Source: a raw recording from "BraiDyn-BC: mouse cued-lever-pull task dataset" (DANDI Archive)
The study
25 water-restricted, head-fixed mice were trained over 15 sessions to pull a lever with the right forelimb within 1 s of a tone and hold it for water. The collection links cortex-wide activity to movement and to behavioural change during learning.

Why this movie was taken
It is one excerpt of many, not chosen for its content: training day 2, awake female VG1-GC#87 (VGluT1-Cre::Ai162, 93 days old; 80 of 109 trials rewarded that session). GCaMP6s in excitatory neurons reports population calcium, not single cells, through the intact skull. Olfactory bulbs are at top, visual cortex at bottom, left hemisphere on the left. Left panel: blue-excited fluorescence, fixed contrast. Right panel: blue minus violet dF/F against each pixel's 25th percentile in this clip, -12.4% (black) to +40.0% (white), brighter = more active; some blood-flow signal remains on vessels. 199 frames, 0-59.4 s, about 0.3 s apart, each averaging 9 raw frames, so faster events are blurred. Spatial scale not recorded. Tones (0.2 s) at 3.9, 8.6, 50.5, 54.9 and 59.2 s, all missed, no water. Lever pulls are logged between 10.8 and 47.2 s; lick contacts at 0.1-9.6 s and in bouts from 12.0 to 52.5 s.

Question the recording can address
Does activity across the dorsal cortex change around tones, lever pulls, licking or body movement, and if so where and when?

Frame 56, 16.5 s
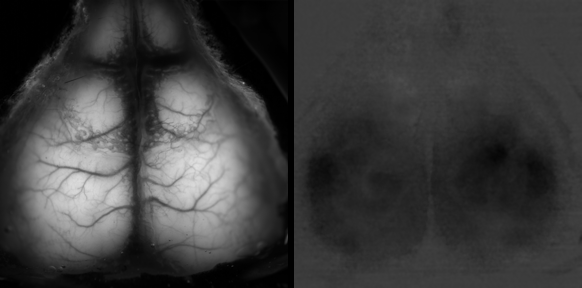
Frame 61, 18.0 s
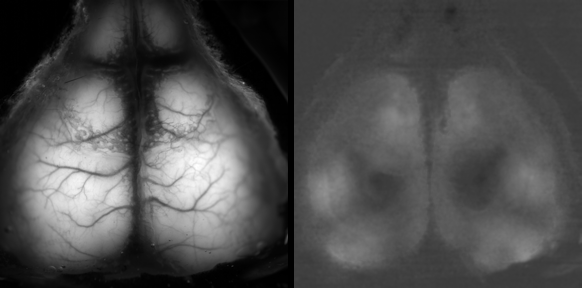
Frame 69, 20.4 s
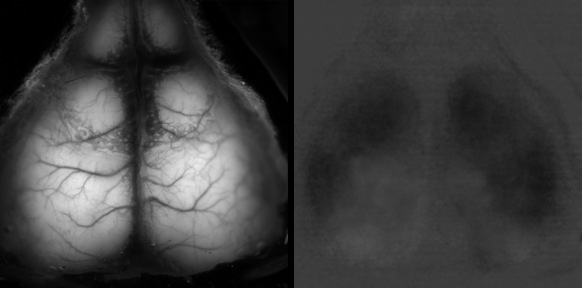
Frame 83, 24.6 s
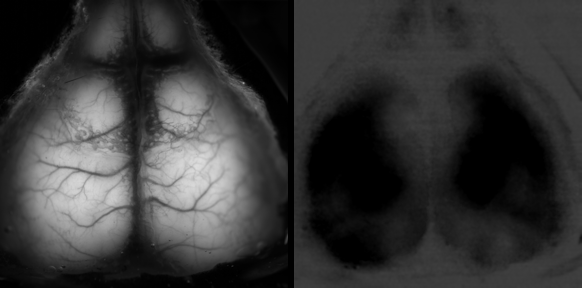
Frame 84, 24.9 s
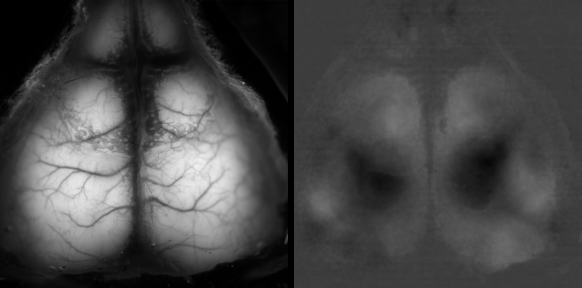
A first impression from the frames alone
The cortex of the limbs about to move is the last to join at pull onset. Seen: at the start of five pull bouts (18.0, 24.9, 30.9, 36.9, 45.6-45.9 s) frontal, lateral sensory and visual areas rise while the limb core stays low, then fills in within about 0.3-0.6 s. At 45.6 s the low is a sharp oblique strip. Established: pre-movement inhibition and sensory gating occur in other work. Inference: active suppression, late feedback or residual blood signal. The low at 39.9-41.4 s without a strong preceding limb episode weakens after-suppression as the sole cause.

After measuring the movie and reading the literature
Limb cortex sometimes lights up after frontal cortex
In five of eleven lever-pull starts in one mouse, all after pauses, the limb-touch cortex stayed dark while frontal cortex lit up about 0.15 seconds earlier; half of that dark patch comes from the blood-flow subtraction, and across all pulls and three other mice limb cortex was not reliably the last area to join.

What speaks against the headline comes first. Of 11 pull onsets after at least a second's pause, limb cortex was strictly the last of four areas in 5 (blue) or 6 (corrected). The five bouts the first reader named supply 4 or 5 of these; the other six supply one. In three other mice limb cortex was last in 10 of 36 onsets, near the one-in-four chance level, and on day 12 this mouse showed no onset deficit in 12 of 12.

What is seen: in the five bouts, medial frontal and posterolateral cortex brighten while a bilateral limb core stays dark for one or two frames, once as an oblique strip. I rebuilt the uncorrected blue signal from the left panel. The core is still behind at onset, by -4.5% on average against -8.9% corrected. The other half comes from the inferred violet signal, high in core and vessels at that moment and subtracted at full gain; the authors used a fitted slope. The corrected panel is also clipped to black just before several of these onsets, so timing rests on blue: core follows frontal cortex by about 0.15 s, half a frame, in 5 of 5 bouts and 8 of 11 onsets with a different ROI set. Against lateral, visual and face cortex the lag is 0.05-0.10 s with intervals reaching zero.

The core is not pushed down selectively. Much of the cortex is low beforehand, and the blue core is flat or rising in the last bin in four of five bouts, falling in one. None of nine pulls repeated within a second shows a deficit. The lag thus belongs to starts after a pause, in this mouse.

It does not need the lever or a limb about to move. In the rest movie, core follows frontal cortex in 12 of 13 cortex-wide rises, including 9 of 10 with low load-sensor movement, though several lags are tiny. One event at 8.1 s closely resembles the named bouts, but visual cortex is as late there. This weakens limb feedback as the explanation, which I had favoured; small paw or whisker movements are unmeasured.

Best reading: a frontal-led rise out of a cortex-wide low, in some bouts of one mouse, exaggerated by the correction. Mechanism is untested. The nearest opened paper (PMC9671502) reports a negative phase before self-initiated pulls, strongest in limb and motor cortex; only the sub-frame order is left as new. The source paper's Fig. 7c may show it but was not available.

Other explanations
1. Limb reafference or movement-related drive, after whisker/face-led activation (15%). For: the source paper says forepaws move before the lever threshold; core becomes one of the most active areas. Against: core-after-M2 in 9/10 low-load rest rises. Not testable here: no paw or whisker video, load only as 2 s means.

2. Pure residual blood-flow artefact (10%). For: violet proxy highest in core at onset; it accounts for half of the mean contrast. Against: blue frames 59-60, 84, 152-153 show the low core, and core lags M2 in 5/5 named bouts at zero subtraction.

3. Active pre-movement inhibition or gating (5%). For: focal bilateral low. Against: flat or rising core in 4/5 bouts, cortex-wide low beforehand, 0/9 short-gap pulls with a deficit, 10/36 last in other mice. Excitatory calcium at 0.3 s cannot exclude it.

4. After-suppression (5%). For: blue rho -0.60 with earlier core activity (p 0.05). Against: corrected rho -0.12 (p 0.73), and the deficit goes with longer gaps (rho -0.59, p 0.057). n = 11. The first reader's counter-argument from 39.9-41.4 s does not hold, because that low is not core-specific.

5. Selection and half-rise bias (contributes to all): dark bouts were chosen, and larger, longer core responses give later half-rise times.

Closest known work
Nearest: PMC9671502 (Mitelut et al. 2022; passages opened). Same: wide-field calcium imaging in mice pulling a lever; a negative phase precedes self-initiated pulls, strongest in limb and motor cortex. Differs: starts about 5 s before, no hemodynamic correction, no statement in the passages read that limb cortex rises last. What is left as new is only a sub-frame order (limb core after M2) in one mouse's post-pause bouts.

PMC8285666 (Esmaeili et al. 2021; passages opened). Same kind: suppression of cortex of the body part about to act with excitation of secondary motor cortex. Differs: orofacial cortex, stimulus-evoked, delayed licking, tested causally.

PMC10120783 (wide-field locomotion preprint; passages opened). Same: marginal decreases before spontaneous locomotion, widespread activation at onset, S1 most active in steady walk. Differs: no sub-second order of limb cortex.

PMC12871110 (Shank3 wide-field forepaw preprint; passages opened). Same: motifs before forepaw movement, one propagating across somatosensory and motor cortex. Differs: no delayed limb core.

PMC13089743 (somatosensory input to motor cortex; abstract only, not opened): relevant to reafference.

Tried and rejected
NOT RUNNABLE: raw violet channel with the authors' fitted slope, 30 Hz frames, paw and whisker video, whole-session averages; only two panels at 0.3 s and 2 s load means exist here.

COULD PROCESSING MAKE IT? Subtraction: makes about half of the mean contrast. Clipping: 0% of core pixels are at black in frames 60-61, 84, 103-104, 123-124 and 152-153, but 27-91% are in frames 82-83, 102, 122 and 151, and 32% on the right in frame 59, so corrected half-rise times are unreliable and I rely on blue. Left-panel saturation: saturated pixels dropped, which removes 37-49% of the core. Averaging 9 raw frames blurs order but should not make one area dark. The 60 s excerpt contains only 11 onsets, and the five were selected.

REJECTED: wholly violet-made; a property of all pulls (0/9 short-gap pulls); tied to the lever (rest rises); 39.9-41.4 s as a core-specific low; my earlier statement that the core joins when gross movement begins (9/10 low-load rises). A check failed on a missing module.

